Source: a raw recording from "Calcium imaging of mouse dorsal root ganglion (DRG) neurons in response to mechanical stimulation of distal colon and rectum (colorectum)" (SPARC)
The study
The authors keep DRGs connected to the mouse colorectum ex vivo, stimulate the gut mechanically and chemically, and ask which sensory neurons respond and where they lie in thoracolumbar and lumbosacral ganglia.

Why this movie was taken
It is one of many recordings made to survey neurons ganglion by ganglion, not chosen for its content. It shows the T12 ganglion of a male mouse, 9.4 weeks, saline group. VGLUT2 sensory neurons express GCaMP6f (brighter when calcium rises). The stimulus, inferred from the file name, is probably graded colorectal distension (15 to 60 mmHg); onset times are not recorded. Top panel: widefield fluorescence, reduced in size. Bottom panel: same field, aligned, showing each spot's rise over baseline relative to its surroundings (black none, white 4%), lightly smoothed. It hides field-wide changes; focus shifts, movement or debris can light it up, and rings or crescents during shifts are probably dust. 175 frames, 0 to 34.8 s, one kept in 20 of 3500, so brief events may be missed. Scale is not recorded; the record's pixel size and frame rate do not fit this file.

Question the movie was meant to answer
Do any neurons in this ganglion change their calcium signal during the recording, and if so where and when?

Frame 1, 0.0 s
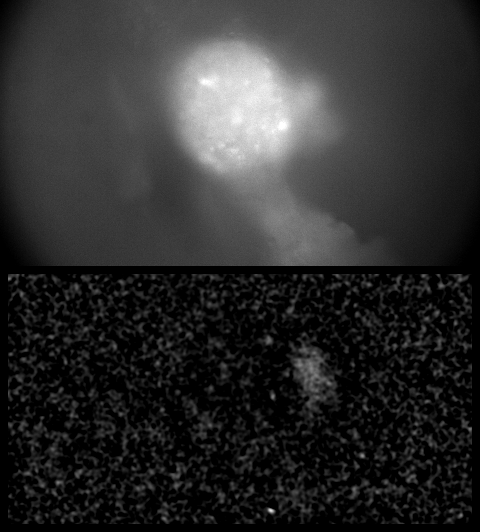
The T12 dorsal root ganglion holds the cell bodies of sensory neurons, some of which probably send an axon to the colorectum and another branch toward the spinal cord. VGLUT2 marks glutamatergic neurons, which are most DRG neurons, so GCaMP6f should report many kinds of afferent, of which gut afferents are known to be a small minority. When distension stretches the gut wall, mechanosensitive endings depolarise and fire. Spikes reaching the soma open voltage-gated calcium channels, and GCaMP6f brightens within a fraction of a second, then fades more slowly. The probable graded distension asks which somata are recruited and at what pressure.

At the start, the ganglion is a rounded, densely labelled mass, with a dimmer strand, probably nerve or root, leaving it and a blurred lobe on its flank. A few somata outshine the rest, but brightness alone could mean more indicator, better focus or higher resting calcium, so it does not show firing. In the rise map, the ganglion body is almost at noise level, apart from faint specks near its lobe-side margin. The broadest signal covers the out-of-focus lobe; it is weak, diffuse and without soma outlines, so slight movement or a focus difference explains it better than one active neuron. No convincing neuronal response is visible yet.

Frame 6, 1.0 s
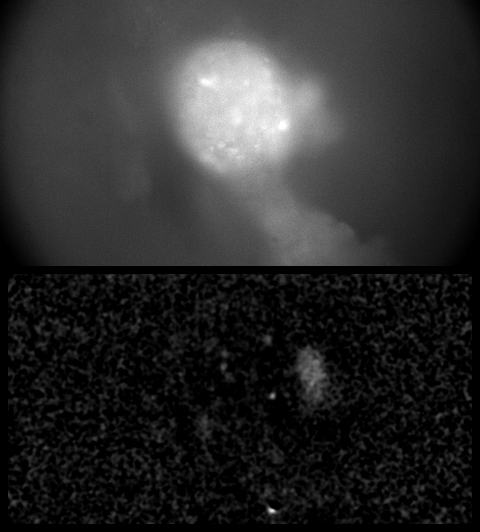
The ganglion stays essentially quiet over this first second: no soma shows the fast rise and slower fade expected of a spike burst. One spot near the lobe-side margin becomes rounder and clearer early on, then holds, but background noise also falls after the first frame, so it may only be easier to see. It lies beside one of the brightest somata, where a tiny displacement could look like a rise; a neuron with steadily raised calcium is possible but unproven. Two very faint specks emerge inside the ganglion late in the interval and need to persist before they count as cells.

The lobe keeps its diffuse signal with no abrupt onset, which fits a lasting focus or position offset better than a burst of firing. A small bright spot on the nerve-like strand was already there at the start and also persists, so it marks no new event. If distension has begun, it has not visibly recruited neurons here, though sparse sampling could miss brief transients.

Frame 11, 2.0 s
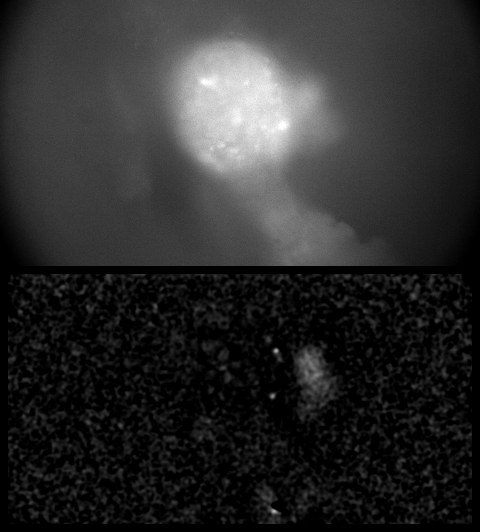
The first plausible candidate for a neuronal calcium rise appears at the ganglion's lobe-side margin. A compact spot, absent at 1.0 s, emerges faintly about 0.4 s later, brightens by the next sampled frame and then holds to 2.0 s. That fast onset and plateau would fit an afferent that begins firing and keeps firing, with calcium entry outpacing clearance, or slow decay of GCaMP6f after a burst. The small tail on the spot could be a second cell or a displaced edge.

Movement remains a serious alternative: the lobe's diffuse signal spreads toward the nerve-like strand, a hazy patch appears on that strand, and faint rings form inside the ganglion, all suggesting a slight shift. The candidate must outlast that shift or fade on its own to count as a response. The older marginal spot stays steady, and the two faint internal specks have not consolidated into cells. Most somata remain quiet, so there is no broad recruitment.

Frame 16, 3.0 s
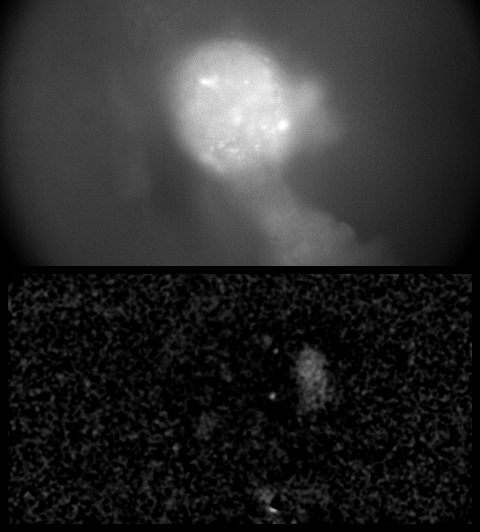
The candidate neuron at the lobe-side margin now behaves more like a cell that fired briefly than one that kept firing. Its GCaMP6f signal, near its peak at 2.0 s, falls over the next second to a small, dim spot in the same place, so the quick rise is followed by a slower fall. If this is neuronal, spiking has probably stopped or slowed, and pumps and buffers are clearing calcium from the soma faster than it enters. The spot's tail fades too, so it remains unclear whether that was a second cell.

The older marginal spot holds steady and the lobe keeps its diffuse signal, so the candidate's fall is not simply shared by everything. That favours a calcium transient, but the faint internal rings also fade, so a settling local shift is still possible. A hazy patch at the ganglion's opposite lower edge has no soma outline. No further neurons are clearly recruited, and without an onset time this single event cannot be tied to distension.

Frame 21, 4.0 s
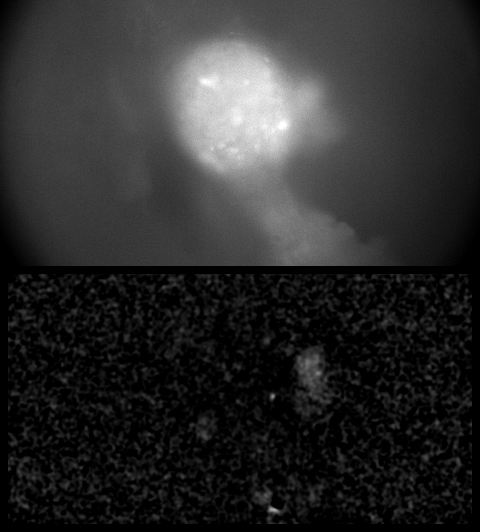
The candidate neuron at the lobe-side margin has probably finished a single calcium transient. Its GCaMP6f signal, already small at 3.0 s, keeps dimming and is nearly lost in the noise by about 3.6 s, with no rebound by 4.0 s. The rise took about 0.4 s, the signal held until about 2.4 s, and the fall then took roughly a second, as expected if a short burst ended and the soma pumped out and buffered its calcium. In lumbosacral DRG somata, GCaMP6f usually returns to baseline within 1–2 s (PMC6513768). A settling local shift could still mimic this.

The older marginal spot beside the bright soma stays lit and even brightens a little, peaking near 3.4–3.6 s and easing back by 4.0 s. This small rise, about 1% of local fluorescence, could be a weak calcium signal of its own, but it is too slight to call. It comes as the candidate fades, so the two have different causes or timing.

No other neuron is clearly recruited. The lobe's diffuse signal only changes shape, and a speck inside it at 4.0 s is too brief to call a cell. The hazy patch near the opposite lower edge waxes and wanes without a soma outline. One brief event shows no sustained response to distension.

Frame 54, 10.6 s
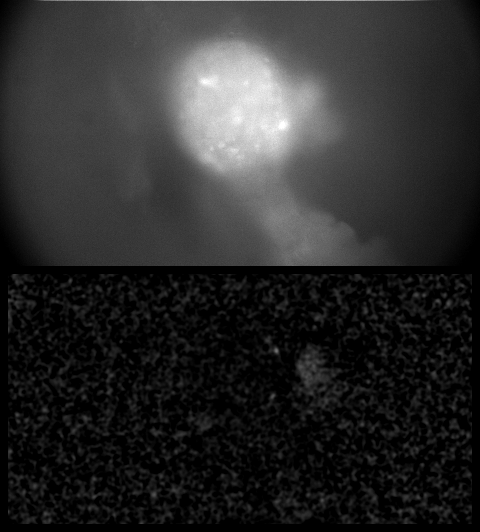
The candidate neuron at the ganglion's lobe-side margin probably raises its calcium a second time. The new compact spot lies in the same place as the brief transient near 2 s, so one soma explains both better than two. It emerges between about 7.6 and 8.2 s, strengthens with small dips to about 9.6 s, and is somewhat dimmer at 10.6 s, about 2% above its surroundings. This rise is slower than the first and could reflect repeated low-rate spiking, with each spike adding calcium before the soma clears the last; in lumbosacral DRG somata, GCaMP6f transients begin to sum above about 0.5 Hz (PMC6513768). A slow local displacement is also possible, since a hazy patch occupies the margin between this place and the lobe from about 4.4 to 6 s.

The older marginal spot beside the bright soma sinks to roughly half its 4.0 s level, the nerve-strand spot is gone by about 7 s, and the lobe dims smoothly by about 2%, faster than the ganglion body. The lower-edge haze is weaker but still present. Gradual creep, loss of focus or bleaching could explain those declines. The candidate's rise runs against them, which favours a local signal. Most somata remain quiet, and without an onset time this isolated rise cannot be assigned to distension.

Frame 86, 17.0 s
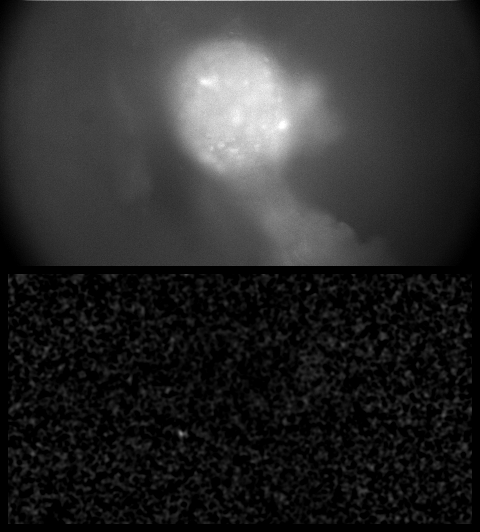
The candidate neuron at the lobe-side margin reaches the highest calcium of its second bout and then clears it. Its GCaMP6f signal climbs again after 10.6 s, peaks near 11.6 s at almost 3% above its surroundings, falls to about half by 12.6–13 s and is lost in the noise by about 15 s. A single spike's signal usually fades within 1–2 s in lumbosacral DRG somata (PMC6513768), so this slower fall would fit low-rate firing that tapered off. Between about 13.8 and 15 s the spot gives way to a hazier patch slightly nearer the lobe, so a local shift may contribute to the end of the event.

The older marginal spot weakens gradually through the interval and the lobe's diffuse signal sinks almost to noise by 17.0 s. Neither shares the candidate's peak, so slow creep, focus change or bleaching is a likelier cause for them than for the candidate.

A compact new spot appears by about 12.8 s just outside the ganglion's lower margin, on the side away from the lobe, and stays nearly in place, with some flicker, to 17.0 s. The surroundings are dim and no soma is visible there. Debris is therefore more likely than a firing neuron, though a deep or displaced cell cannot be excluded. Within the ganglion, no other soma shows clear recruitment.

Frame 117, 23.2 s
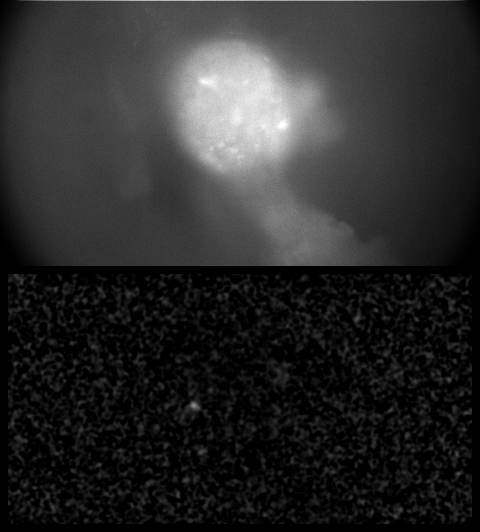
A second candidate neuron, inside the ganglion's lower part on the side away from the lobe, probably raises its calcium. A patch emerges from about 18.6 s, gains much of its strength within roughly a second, holds from about 19.4 to 21.6 s, then steps up to a peak about 2.5% above its surroundings at 22.0–22.8 s and is only slightly lower at 23.2 s. It is broader than the compact spots at the lobe-side margin. A rise in two steps could reflect firing that began at a low rate and then quickened, adding calcium faster than the soma clears it. Slow local refocusing remains possible.

The spot outside the lower margin is probably drifting debris: it is brightest near 18.2 s, its place then empties, and a similar spot lies farther from the ganglion from about 19 s and creeps outward until about 23 s, as a soma fixed in tissue would not. The candidate stays put meanwhile, which favours a cell.

A faint spot in the upper ganglion also rises between about 19.2 and 20.4 s, but it is too weak to call a response. The lobe-side candidate is silent throughout and the other somata show no clear recruitment. One weak rise cannot be tied to a distension step.

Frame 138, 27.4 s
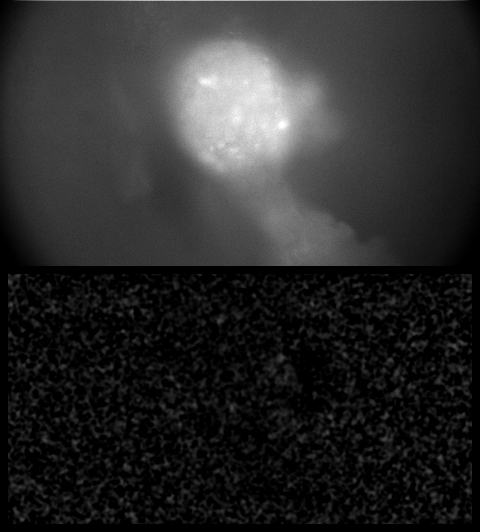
The second candidate neuron, in the lower ganglion away from the lobe, has probably slowed its firing and cleared most of its calcium. Its signal is still clear at 24.0 s, weakens through 24.6 and 25.2 s, and is down to a faint residue by 26.0 s. This fall over about two seconds in the same place would fit spiking that tapered off, with extrusion and buffering overtaking calcium entry. A slow local focus change could still produce both phases.

The lobe-side candidate brightens again, briefly, from about 24.2 to 25 s, to roughly half its earlier height. It may be a short third bout of firing, but a diffuse rise spreads along the same margin from about 24.4 s and soon swamps the spot. The adjoining lobe now falls below its surroundings; that darkening continues a steady decline and is not a new event. The diffuse margin signal looks more like slow displacement or refocusing than recruitment of many neurons there.

A compact spot in the upper ganglion appears from about 26 s, where a faint rise was seen near 20 s, peaks near 27.0 s and is weaker but still present at 27.4 s. Its return to one place makes it a possible third candidate neuron. No broad recruitment is visible, so a distension response remains undemonstrated.

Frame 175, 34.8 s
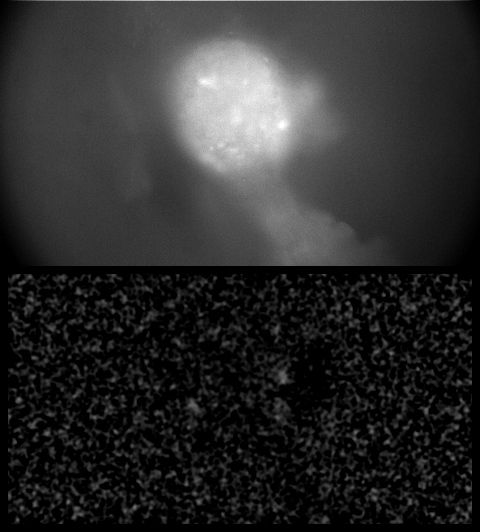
A third candidate neuron, in the upper ganglion, gives the clearest late calcium rise. Its GCaMP6f signal, already raised at 27.4 s, fluctuates, climbs sharply to a peak about 3% above its surroundings near 29.0 s, and fades into noise by about 30.6 s. A climb over less than a second and a slower fall would fit a burst added to lower-rate firing, followed by calcium clearance. It stays in place and has no paired dark edge, which favours a cell over a shift, although it is weak.

The second candidate neuron, in the lower ganglion away from the lobe, rises again in the same place as before. It emerges near 29.6 s, is clear by 30.0 s, peaks near 31.0 s and then stays raised, with flicker, to the end. Renewed low-rate firing could do this. A dark patch adjoins it, but that patch was already there near 27.8 s, before the spot returned, so a simple displacement explains the rise less well.

The lobe-side candidate shows only a faint flicker near 29.2 s. The margin stays diffusely raised beside the darkening lobe; a brighter point on it peaks near 32.6–32.8 s and fades by about 33.4 s, and another at 34.8 s coincides with noisier background. Neither separates from that edge. The ganglion ends with a few weak, isolated candidates that rise at different times and no demonstrated distension response.

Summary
The T12 ganglion houses sensory neurons that carry signals from the periphery to the spinal cord. When a peripheral ending fires, spikes reaching the soma open calcium channels and GCaMP6f brightens, then fades as pumps and buffers clear the calcium. Here nearly all somata stay at baseline for 34.8 s.

Three sites in the ganglion rise and fall, each by only about 2–3% over its surroundings. One, at the upper lobe-side margin, rises at 1.4–3.6 s, again from about 8 to 15 s with its peak near 11.6 s, and briefly at 24–25 s. One, in the lower ganglion away from the lobe, rises at about 18.6–26 s and from 29.6 s to the end. One, in the upper ganglion, rises faintly near 20 s and then from 26 to 30.6 s, peaking at 29.0 s. Meanwhile the lobe dims smoothly by about 8%, against about 2% for the ganglion body, which fits drift or bleaching better than firing.

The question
Yes, probably, but weakly. Three sites change locally and return to the same place, as fixed somata would, and allowing for small shifts or focus changes does not remove them. The lobe-side site is the best supported, because a spot there also rises and falls by a similar amount in two other recordings of the same field. The lower and upper sites are as broad as clearly responding somata in other recordings from this mouse, but they are seen clearly only here. Two of the strongest neurons in those other recordings of this field change by 8% or more, and both stay flat in this one, so the ganglion holds responsive cells that were not recruited. A distension response cannot be tested: stimulus onsets are unknown, and brief transients may fall between kept frames.

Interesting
1. The lobe-side site is active several times, first fast and then slowly, and again in other recordings. One afferent may fire spontaneously or at a low rate; in lumbosacral DRG, single spikes usually give more than 3% and fade within 1–2 s, and they begin to sum above about 0.5 Hz (PMC6513768). The small size here could mean a deep or blurred cell. Confidence is moderate, since the spot is as small as the debris outside the ganglion and lies near a shifting edge. All 3500 frames, the pressure trace and nerve block with lidocaine would test this.

2. The three sites peak one after another and never together. Low-threshold lumbosacral colorectal afferents respond at every pressure step from 15 to 60 mmHg (PMC6513768), so rising distension should add cells and keep earlier ones active. This order fits independent ongoing activity better, though T12 cells may differ. In mice, tracing finds few distal-colon neurons in T12, which mainly serves the proximal colon (PMC11263295). Repeated steps with recorded onsets would decide.

3. The spot beside the bright soma is raised at 0 s, brightens slightly near 3.5 s and then declines for most of the movie, and it is flat in the other recordings of this field. A neuron could be clearing calcium from earlier firing, but so slow a fall fits creep of the tissue at least as well. A longer pre-stimulus baseline and confocal imaging would show which.

